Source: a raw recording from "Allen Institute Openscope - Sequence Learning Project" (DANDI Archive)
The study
Head-fixed mice on a running wheel passively watch three 2 s natural movie clips (A, B, C) while two-photon microscopy images four visual cortical areas at two depths each. Random-order sessions come before and after training on a fixed A-B-C sequence, to ask whether cortical neurons come to predict it and whether several areas do so.

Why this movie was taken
It is one routine recording of many, not chosen for its content. Awake mouse 703102 (female, 129 days, Cux2-CreERT2;Camk2a-tTA;Ai93), with no earlier training on record, 61 min into the session; anteromedial visual cortex (AM), 265 µm deep. GCaMP6f in upper-layer excitatory neurons brightens when a cell fires. Left: fluorescence. Right: dF/F against each pixel's median in this clip, 0% black to 111% white; flickering speckle is noise. Pixels 1.2 µm; 142 frames, about 0.42 s apart, each averaging 4 raw frames, so fast events are blurred. Motion-corrected, cropped, shrunk and smoothed. Onsets (s): A -1.2, 2.8, 8.8, 10.8, 18.8, 24.8, 32.8, 44.9, 46.9; B 6.8, 14.8, 16.8, 22.8, 26.8, 28.8, 40.9, 54.9, 58.9; C 4.8, 34.8, 36.9; grey otherwise. Recorded running speed: 58-91 cm/s (3 s means).

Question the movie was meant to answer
Which cells change in brightness, when, and is there any relation to the clips, grey screen or running?

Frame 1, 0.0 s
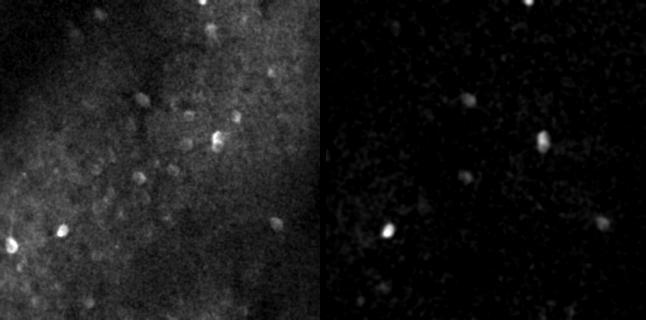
Excitatory pyramidal neurons in upper layers of AM, a higher visual area, receive input from primary visual cortex and other areas, along with signals about behavioural state such as running. When one fires, calcium enters through voltage-gated channels and binds GCaMP6f, which brightens within a fraction of a second and fades over roughly a second. Brightness therefore follows recent spiking, smoothed further here by frame averaging. The diffuse glow between somata is neuropil, the mixed signal of many dendrites and axons. The session asks which cells respond to clips A, B and C in random order; with no training on record, it serves as a reference before any sequence could be learned.

At this moment the mouse is about 1.2 s into clip A and running fast. Activity is sparse: only a handful of somata stand above their own medians, most strongly one toward the lower left, an elongated soma or touching pair right of centre and a cell cut by the upper edge, with three or so weaker ones. The bright cell at the left edge is nearly absent from dF/F, so it is near its usual level, probably from high resting calcium, strong indicator expression or sustained firing. Clip A may be driving the active cells, but running or spontaneous firing could too; repeats must decide.

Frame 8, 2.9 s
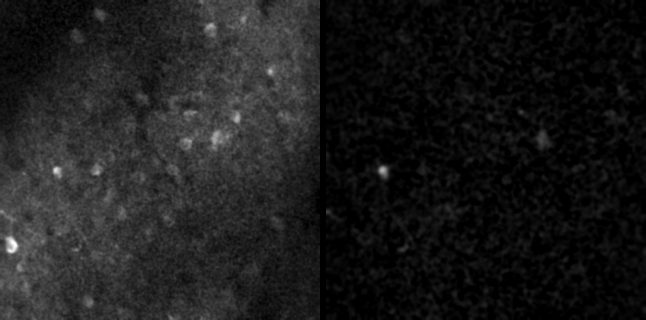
The active set has turned over almost completely: AM neurons here fire brief, staggered bursts rather than as one population. The cells lit at 0 s were mostly already fading before clip A ended at 0.8 s, the elongated soma or pair fastest and the lower-left cell over about a second. A few others rose weakly late in the clip and faded soon after.

The strongest new events began in grey, one after the other. A left-of-centre neuron fired first: dark at 0.8 s, it was close to saturation at 1.3 s, half a second after A ended. By 1.7 s it was already dimming as a neighbour farther left fired, probably in a burst, with its dendrites lit, probably by back-propagating spikes. These dimmed by 2.1 s while that soma stayed bright, as expected because thin processes clear calcium faster. Either event could be an offset response or spontaneous firing; sustained running alone does not explain the timing.

Clip A has just restarted, too recently to credit the pair's faint brightening to it.

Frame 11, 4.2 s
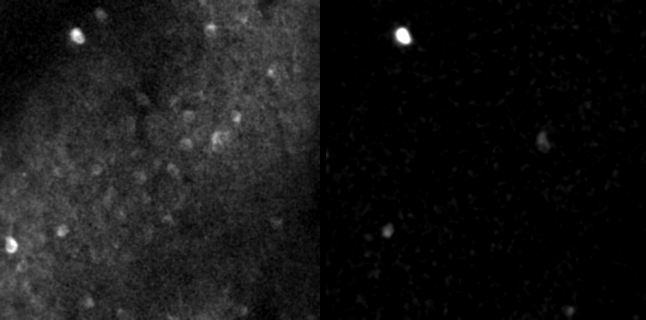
With clip A running, AM again recruits only a few neurons. Between 2.9 and 3.4 s an upper-left neuron fired, probably in a strong burst. Its dendrites lit with it, then dimmed by 3.8 s and vanished by 4.2 s while the soma stayed at the top of the dF/F scale, repeating the dendrite-first clearance seen earlier. A long process near the upper edge followed a similar course; its parent soma is uncertain.

The elongated soma or pair brightened clearly by 3.4 s, held, then faded by 4.2 s, so its faint earlier rise was probably real activity. It was also active during the previous A, making it the better candidate for clip drive. The upper-left neuron was not among the strongest cells at a similar point in that clip, so its burst may be spontaneous or an unreliable response.

A lower-left cell peaked near 3.8 s, while the neuron that fired in grey returned to baseline.

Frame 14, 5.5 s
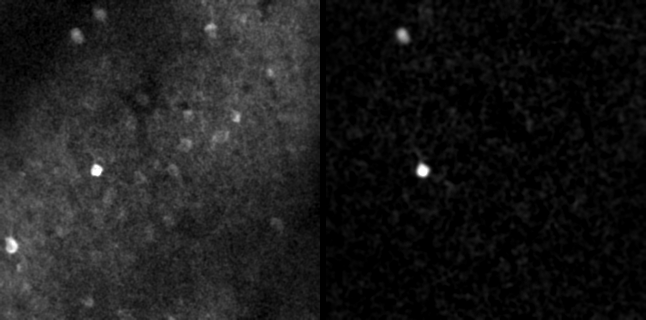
The change of clip coincides with another change of active neuron in AM. Clip C replaced A at 4.8 s, and the left-of-centre neuron, at baseline since its grey-screen burst had faded, rose modestly by 5.0 s, then to the top of the dF/F scale by 5.5 s. That stepwise climb suggests spikes kept coming, probably as a burst. A faint stub rising from the soma, and perhaps a second process at its lower right, fit calcium entry into proximal dendrites. The timing suits a visual response to C, or to the A-to-C switch. This is, however, the neuron that fired half a second after the previous A ended, and the screen was grey then, so the end of A is what its two bursts share. Two events cannot exclude spontaneous firing.

The upper-left neuron faded steadily without a new rise, consistent with slow calcium clearance after a strong burst. The elongated soma or pair was nearly at baseline by 4.6 s, before A ended, so any drive by A was transient within the clip. The lower-left cell faded by 5.0 s.

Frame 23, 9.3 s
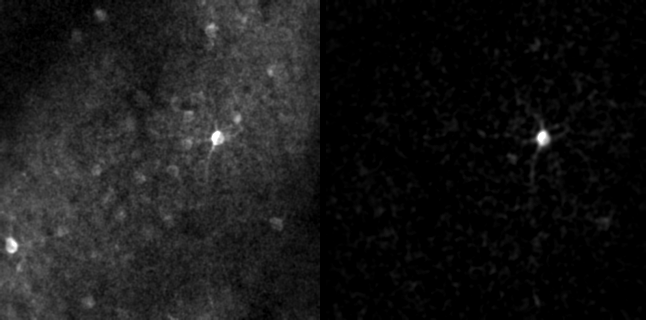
AM's strongest response to the returning clip A comes from one member of the group right of centre, and this shows that the "elongated soma or pair" has at least two touching neurons. The right-hand cell fired first, between 6.3 and 6.7 s, late in clip C, with short proximal processes lit; it was nearly at baseline by 8.4 s. By 9.3 s, about half a second into A, its left-hand partner is at the top of the dF/F scale, with several dendrites lit as in earlier bursts. This site has now been active in three A presentations, and the right-hand cell's own position stayed dark in the first two, so the left-hand neuron is the candidate for A drive in all three.

The left-of-centre neuron was already dimming before C ended, apart from a small re-rise at 6.7 s, as two other cells rose weakly. Clip B recruited little: two faint signals at 8.4 s, gone by 9.3 s. The upper-left neuron took over 4 s to fade, probably from heavy calcium loading or trailing spikes.

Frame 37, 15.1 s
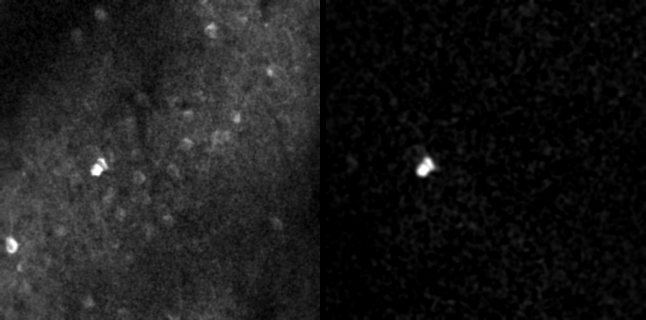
Clip A now drives one AM neuron repeatably. Two back-to-back presentations each catch the left-hand member of the touching pair at the top of the dF/F scale about half a second in (9.3 and 11.4 s), dendrites lit. It dims between them and is near baseline by 13.0 s, just after A ends. The site brightened at a similar delay at 3.4 s, so an A-evoked response to an early part of the clip is now likely.

Other cells join less consistently. The lower-left neuron again peaks about 0.9 s into A but is weak in the repeat. A central neuron is already rising at 10.5 s, before the repeat begins, and saturates at 10.9 s, so it fired around the A-to-A change rather than in answer to the repeat. The lower-right cell is faint at 9.3 s, then clear with processes lit at 11.4 s.

As grey returns, the left-of-centre neuron saturates by 13.5 s, its third burst soon after an A ended, although it stayed silent when A followed A. It half fades, then fires again by 14.7 s, still in grey. Its touching upper-right neighbour is dark throughout grey and brightens strongly only at 15.1 s, 0.3 s into B, so a response to B is possible for that cell.

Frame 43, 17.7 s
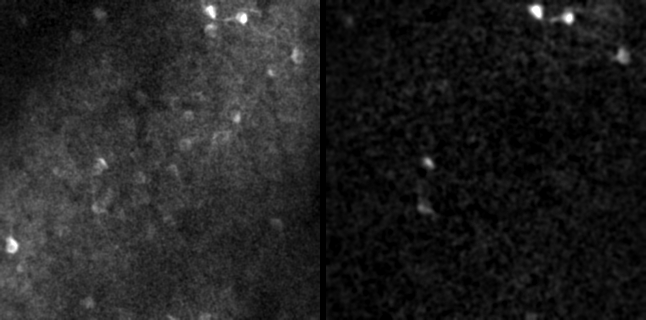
AM's response to clip B separates the two touching neighbours left of centre. Their overlapping signals decay by 16.4 s, the left cell first. Then, about 0.4 s into the second B, the right-hand cell fires strongly alone at 17.2 s, dimming by 17.7 s. It also rose from baseline 0.3 s into the first B, after its neighbour had been active alone in grey, so B drive is plausible, although it did not respond to the B at 6.8 s. Its neighbour's firing is better tied to the end of A, to grey, or to spontaneous activity.

The A-driven neuron stays near baseline through both clips, supporting a preference for A over a general response to clip onset or running. A lower-edge cell peaked at 16.0 s, 1.2 s into the first B, and is only faintly rising now. Two upper-edge neurons are newly at the top of the scale with thin processes lit, consistent with strong bursts; the left one was only weakly active in the preceding B and the right one not at all. The whole field also brightens by a similar amount everywhere, even in its darkest parts, so screen light reaching the detector is a likelier cause than tissue-wide calcium.

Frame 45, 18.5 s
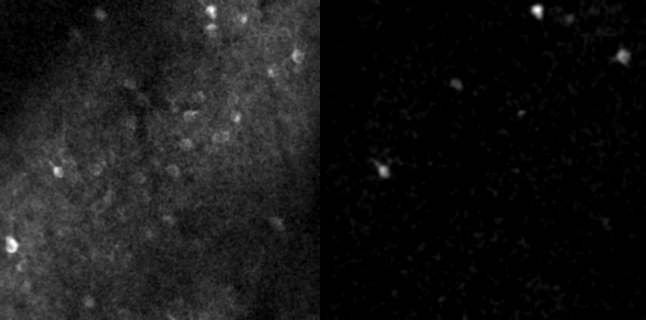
Late in the second clip B, AM's active set turns over again, with new firing well after clip onset. A far-left neuron, only faint at 18.1 s, is clearly bright by 18.5 s, with a short process lit toward its upper left. It therefore fired 1.3-1.7 s into B, probably as a burst whose calcium reached the proximal dendrite. It might follow a late feature of B, but it was silent in the preceding B, and it is the neuron that burst in grey at 1.7 s with its dendrites lit, so spontaneous firing is at least as likely. A weaker cell in the upper part of the field also rises.

The two upper-edge neurons now separate. The right one loses its lit process by 18.1 s and is nearly at baseline by 18.5 s, while the left stays bright, probably from trailing spikes or a heavier calcium load. Near the right edge, another neuron stays moderately bright with short processes lit, suggesting continued spiking.

The left-of-centre cells fade; the upper one falls from about 60% to 14% dF/F within 0.4 s, as expected when a brief burst simply stops.

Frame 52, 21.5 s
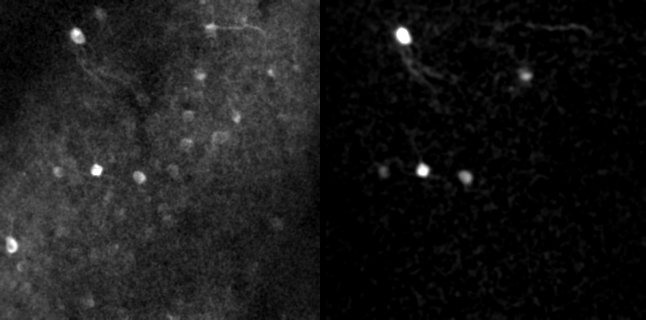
Clip A again drives the left-hand member of the touching pair, strengthening its A preference: this AM neuron is rising at 18.9 s, saturates with dendrites lit at 19.4 s, 0.6 s into A, then fades to near baseline by 21.0 s. The lower-right cell brightens modestly at 19.4 s, its third A in a row, so it is a weaker candidate.

Around A's offset at 20.8 s, the central and left-of-centre neurons fire in turn. The central one leads, rising by 20.6 s and saturating at 21.0 s, and it likewise began late in an A at 10.5 s, so a late feature of A could drive it. The left-of-centre neuron is rising at 21.0 s and saturates at 21.5 s. It has now fired within 0.7 s of every change from A to grey and at the change from A to C, though not when A followed A, so a response to the end of A is gaining support.

The upper-left neuron also bursts by 21.5 s, dendrites lit, in grey this time, which weakens A drive as its cause. The long upper-edge process lights with it again, perhaps through shared input or a common parent.

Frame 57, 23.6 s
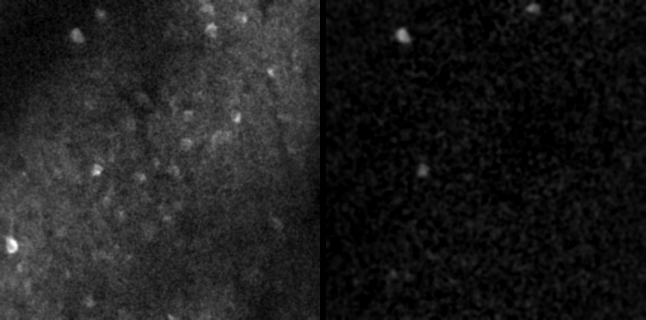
AM moves into clip B mostly by clearing calcium from earlier bursts, with little new recruitment. In the upper-left neuron the dendrites are almost dark by 21.9 s, while the soma declines steadily and still stands out at 23.6 s. This repeats its slow fade after the earlier burst.

The central and left-of-centre neurons part company after their bursts. The central cell is down to about 19% dF/F by 21.9 s and at baseline by 22.3 s, but the left-of-centre cell dims only partly and brightens again at 22.7 s, suggesting renewed spiking in grey just before B starts at 22.8 s. It then loses most of its signal through the first 0.8 s of B, so B does not appear to sustain it.

Its touching upper-right neighbour, the candidate for B drive, shows no clear response by 0.8 s into B, which weakens that idea. The left of the two upper-edge neurons that burst in the previous B brightens modestly at 23.1 s and holds at 23.6 s, a weak recurrence in the same clip.

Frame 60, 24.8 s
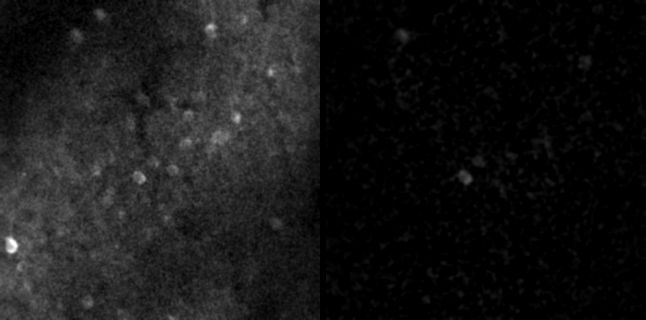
AM stays quiet through the second half of clip B, when calcium clearance again outweighs new firing. The left-of-centre neuron is faint by 24.0 s and lost in noise by 24.4 s. The upper-left neuron keeps fading without a new rise and is only slightly above baseline at 24.8 s, over 3 s after its burst, so this B did not visibly re-engage it. The upper-edge neuron is already down by 24.0 s.

Neither the far-left neuron nor the lower-edge cell, each active in one earlier B, brightens clearly here, which weakens B drive as their explanation. The fast running has not kept the population active either.

At 24.8 s the central neuron brightens moderately, with a weaker neighbour to its upper right. This coincides with the B-to-A switch, too early to credit A. The same neuron began firing shortly before two earlier clip ends, at 10.5 and 20.6 s, both in A, so late-clip drive no longer needs to be specific to A, and spontaneous firing remains possible. The touching pair right of centre shows no clear response yet.

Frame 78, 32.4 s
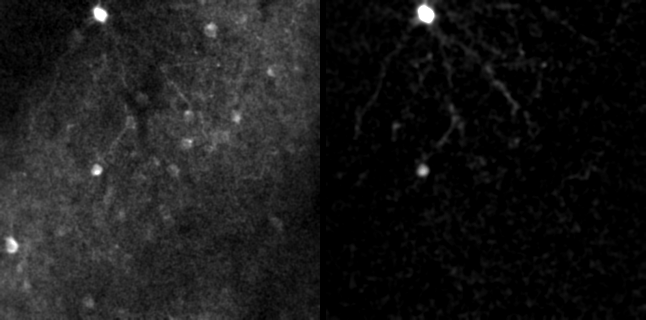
Grey now follows B for the first time, and AM produces its strongest event here. A neuron at the upper edge, near baseline at 31.1 s, saturates by 31.5 s, 0.7 s after B ended, and the wide fan of dendrites below it is still lit at 32.4 s, probably a strong burst carried into the arbor by back-propagating spikes. It is the right-hand neighbour of the earlier upper-left neuron. The left-of-centre neuron fired just before it, bright at 31.1 s and saturated at 31.5 s, so its firing after clip ends is not exclusive to A; the branch near it could belong to either neuron.

Before that, A saturated the left-hand member of the touching pair by 25.2 s, 0.4 s in, dendrites lit, and that neuron stayed dark through both Bs. Two lower-left neurons and a cell at the lower edge followed within A. At the A-to-B change the left-of-centre neuron rose only weakly.

Two B responses repeat. The lower-edge cell of the B at 14.8 s fires at 27.8 and 29.9 s, 1.0-1.1 s into each B, and another neuron, above and right of the left-of-centre cells, fires at 28.6 and 30.7 s, 1.8-1.9 s into each. B drive gains support for both, although the touching B candidate misses both clips.

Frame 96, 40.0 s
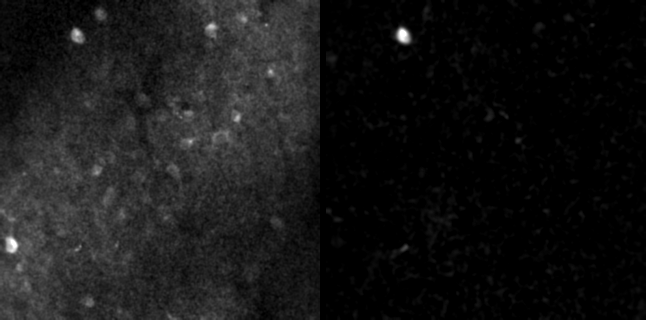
AM again recruits its probable A neuron. The left-hand member of the touching pair is already bright at 33.2 s, 0.4 s into A, and still strong at 33.7 s, with weaker signals in a central-field neuron and several lower-left cells. All are near baseline by 34.9 s, just after A ends. The left-of-centre neuron stays dark at this A-to-C change, unlike the one at 4.8 s.

Two consecutive C clips recruit little. The pair's right-hand member does fire again, moderately, at 37.0 s, 2.2 s after the first C began and just inside the second, close to its 1.9 s delay in the earlier C. It stays silent at the end of the second C, so late-C drive is possible but unreliable. A lower-right neuron brightens with it.

The upper-edge neuron's dendrites clear by 33.7 s, but its soma takes about 8 s to fade, probably from heavy calcium loading or trailing spikes.

The upper-left neuron, faint at 38.7 s, saturates by 39.1 s, 0.2 s into grey, with dendrites and the long upper-edge process lit for a third time; by 40.0 s only the soma is bright. A second grey-period burst further weakens A drive, and spontaneous firing remains plausible. The left-of-centre neuron is only faint at this change from C to grey.

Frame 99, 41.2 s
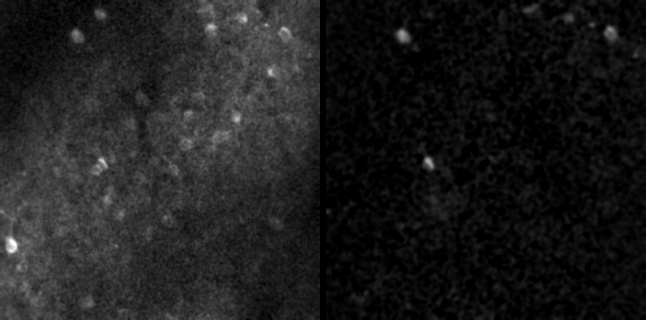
Within about 0.3 s of clip B, one AM neuron fires: the right-hand cell of the touching pair left of centre. It was at baseline at 40.8 s and is clearly bright by 41.2 s, while its left neighbour stays near baseline, so the two are again separable. The timing resembles its firing alone early in the B at 16.8 s and its rise 0.3 s into the B at 14.8 s, which revives its candidacy for B drive, though it missed the Bs at 6.8, 22.8, 26.8 and 28.8 s. The preceding grey followed C, so post-A activity does not explain this event.

A neuron near the upper right corner also rises, as it did late in the B at 14.8 s, with weaker cells along the upper edge. The speckle across the rest of the field brightens evenly at each B, probably as screen light, so the weakest of these signals are not secure.

The upper-left neuron declines steadily from saturation through late grey into B without a new rise, so calcium clearance dominates there. B has not visibly re-engaged it.

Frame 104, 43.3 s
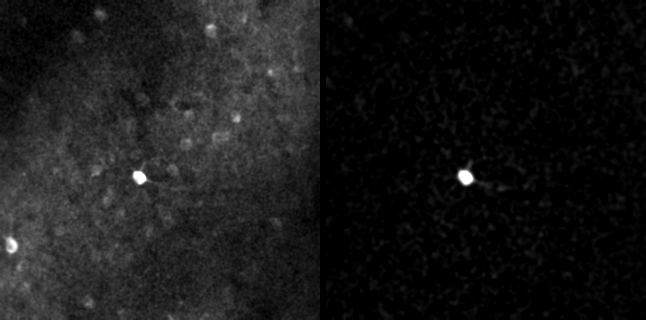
As clip B gives way to grey, the central neuron of AM takes over. It is at baseline at 42.5 s, moderately bright at 42.9 s with a right-hand process already lit, and saturated at 43.3 s with a second short process above the soma. This growing calcium load suggests continued spiking, probably with back-propagation into proximal dendrites. Being lit right at B's offset, it may have started firing late in B, so a pure offset response is doubtful; it also began just before clip ends at 10.5 and 20.6 s.

Within B, cells fired in staggered bursts. The right-hand cell of the touching pair was already faint by 41.7 s, when a separate neuron to its lower left brightened until 42.1 s; that is not its partner, which stayed dark. The upper-right neuron peaked at 42.1 s and was nearly gone by 42.9 s; its lower neighbour, also active in the B at 16.8 s, appeared only at 42.5 s. The lower-edge cell peaked about 1.2 s into B, within 0.2 s of its delay in three earlier Bs, so B drive regains support, though two Bs missed it entirely. The upper-left neuron simply faded.

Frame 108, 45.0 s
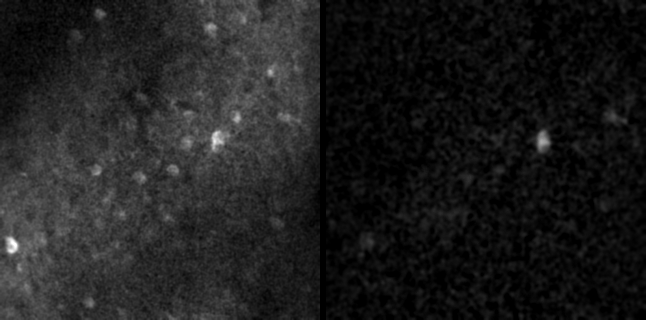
AM probably begins its A response again: the left-hand member of the touching pair, at baseline through the grey, is clearly bright at 45.0 s, about 0.1 s after A starts. It was likewise already rising 0.1 s into the A at 18.8 s, suggesting an early onset, though frame averaging blurs the exact latency and saturation has not been reached. A neuron near the right edge also brightens weakly, perhaps with a short process. Speckle rises across the field too, as it does briefly at other A onsets, and screen light is the likelier cause than neuropil calcium; the pair's local signal stands well above it.

During the preceding grey, the central neuron mainly cleared calcium. Its processes are dark by 43.8 s while the soma stays saturated; the soma then dims to near baseline by 45.0 s, much faster than the upper-left neuron's fades, suggesting little further spiking. A weak neighbour to its upper right appears at 44.6 s. The left-of-centre neuron, which fired after A and after one B, stayed dark, and no other strong new burst began in this post-B grey.

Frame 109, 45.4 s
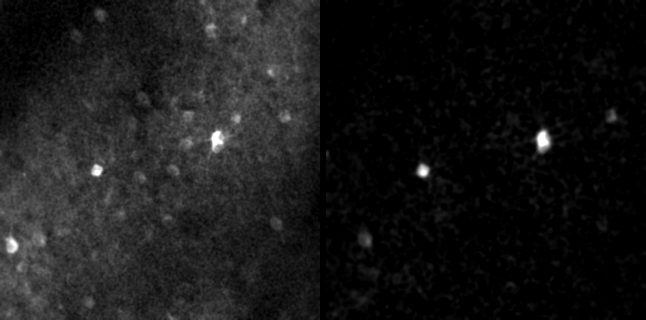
Clip A again recruits its most reliable AM neuron. The left-hand member of the touching pair climbs from clearly bright to the top of the dF/F scale by 45.4 s, about 0.5 s into A, matching its delay in several earlier presentations. The continued rise suggests it kept spiking after onset. Only faint stubs show beside the soma, so dendritic calcium looks weaker than in its strongest earlier bursts. The lower part of the site is also lit; it lies below the neuron, not at its right-hand partner, which is dark, so it may be a thick proximal process, another cell or signal spread.

The left-of-centre neuron, at baseline at 45.0 s, is near saturation one frame later, so it probably fired a brief burst within A. Firing this early in A does not fit a pure response to the end of a clip. A lower-left cell also rises modestly, as in earlier A clips, while the right-edge neuron holds weakly. The field-wide speckle has subsided, so these local rises are not a general brightening.

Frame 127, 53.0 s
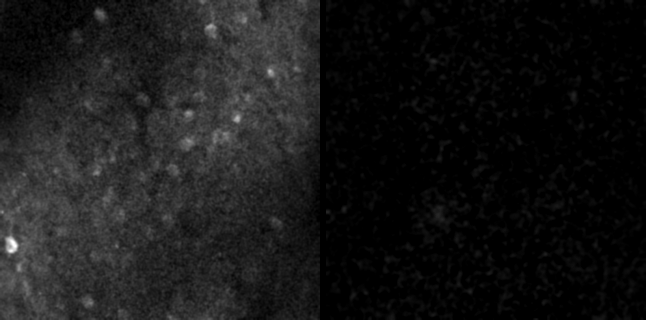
Two back-to-back A clips again each recruit AM's most reliable neuron. The left-hand member of the touching pair is near baseline by 46.7 s, late in the first A, then saturated again by 47.1 s, 0.2 s into the second, so it must have fired again. It is dark by 49.2 s, just after A ends. A smaller neighbour to its lower right, upper-edge neurons and the lower-right cell also brighten within the second A, keeping the lower-right cell a weaker A candidate. Two more neurons, far left and left of centre, rise late in the clip.

The left-of-centre neuron, dark through the A-to-A change and the second A, saturates at 49.2 s, 0.3 s after A, with a weak upper-right neighbour and perhaps a faint right-hand process. It has now fired within 0.7 s of all four changes from A to grey, which makes a response to that change likely, although its burst within A at 45.4 s shows that this is not its only drive.

Its calcium mostly clears by 50.5 s, and from 51.7 to 53.0 s there is almost no somatic activity. Fast running without visual input therefore does not keep these cells firing.

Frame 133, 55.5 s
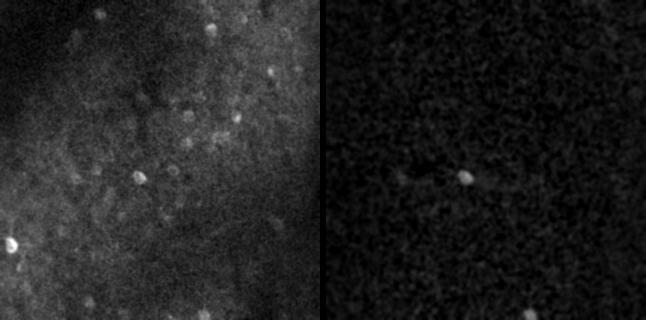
Clip B ends a long silence in AM by recruiting two neurons almost together. Grey had lasted since 48.9 s, and through 54.7 s no soma newly stood above baseline after the left-of-centre neuron's burst had faded, although the mouse was still running fast, so running alone is not sufficient to drive these cells. At 55.1 s, 0.2 s into B, they are still quiet. By 55.5 s the central neuron and the lower-edge cell are both bright, so they probably fired brief bursts 0.2-0.6 s after onset.

The lower-edge cell also fired in the Bs at 14.8, 26.8, 28.8 and 40.9 s, which supports B drive, though it missed those at 6.8 and 22.8 s and was weak at 16.8 s. The central neuron burst at the end of the previous B but showed no such early response in other Bs. The right-hand cell of the touching pair, which fired early in three Bs, is silent here.

The even speckle across the field, probably screen light, recurs at each B. The faint left-hand signal falls on the neuron that lit at 42.1 s, so it may be a real response, but the streaks beside the central soma are not secure evidence of dendritic calcium.

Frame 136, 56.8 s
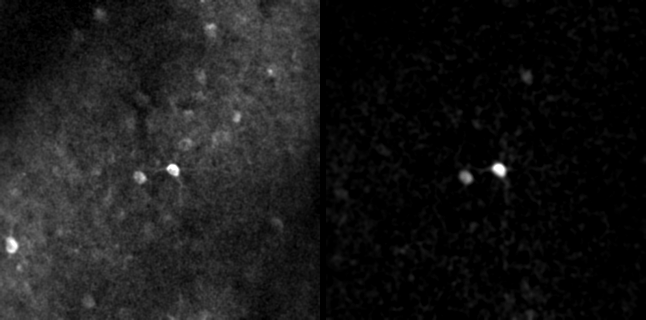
AM's clip B activity runs as a relay of brief bursts rather than a shared response. The central neuron and the lower-edge cell both peak at 56.0 s, 1.1 s into B. The first then fades steadily, and the second is nearly gone by 56.8 s. The lower-edge cell has peaked 1.0-1.2 s into each of the five Bs it answered strongly, so its timing is steadier than its reliability, and B drive gains support. The faint left-hand signal of 55.5 s was real: that soma is clearly brighter at 56.0 s and mostly gone at 56.4 s, and it had also peaked about 1.2 s into the previous B.

An upper neuron lights briefly at 56.4 s. The central cell's upper-right neighbour, only faint then, saturates at 56.8 s with several dendrites lit, probably from a burst with back-propagating spikes. It began before B's offset, so this is not an offset response. It was never more than faint in the preceding eight Bs, including the one before, so late-B drive is not supported by repeats.

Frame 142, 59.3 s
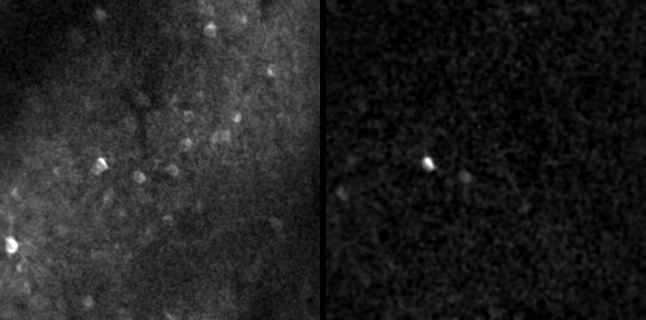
The central neuron fires a second, stronger burst as clip B gives way to grey. It had been fading at 56.8 s, then saturates with several dendrites lit at 57.2 s, 0.3 s after offset. Its upper-right neighbour has already dimmed sharply, so the two did not burst in step. The dendrites mostly clear by 57.6 s, while the soma fades until 58.9 s. The same neuron, with the same right-hand process, burst across the B-to-grey change at 43.3 s and across an A-to-grey change at 21.0 s, but it stayed silent at others and began before the offset in both, so a link to clip changes is possible and spontaneous bursts remain so.

By 59.3 s, 0.4 s into another B, the right-hand cell of the touching pair left of centre is strongly bright, having been faint at onset, while its partner stays near baseline. This is the fourth B it has answered early, though it missed five. The central neuron shows no new rise, weakening its early-B candidacy. Speckle rises field-wide, probably as screen light, so the faint far-left signal is not secure.

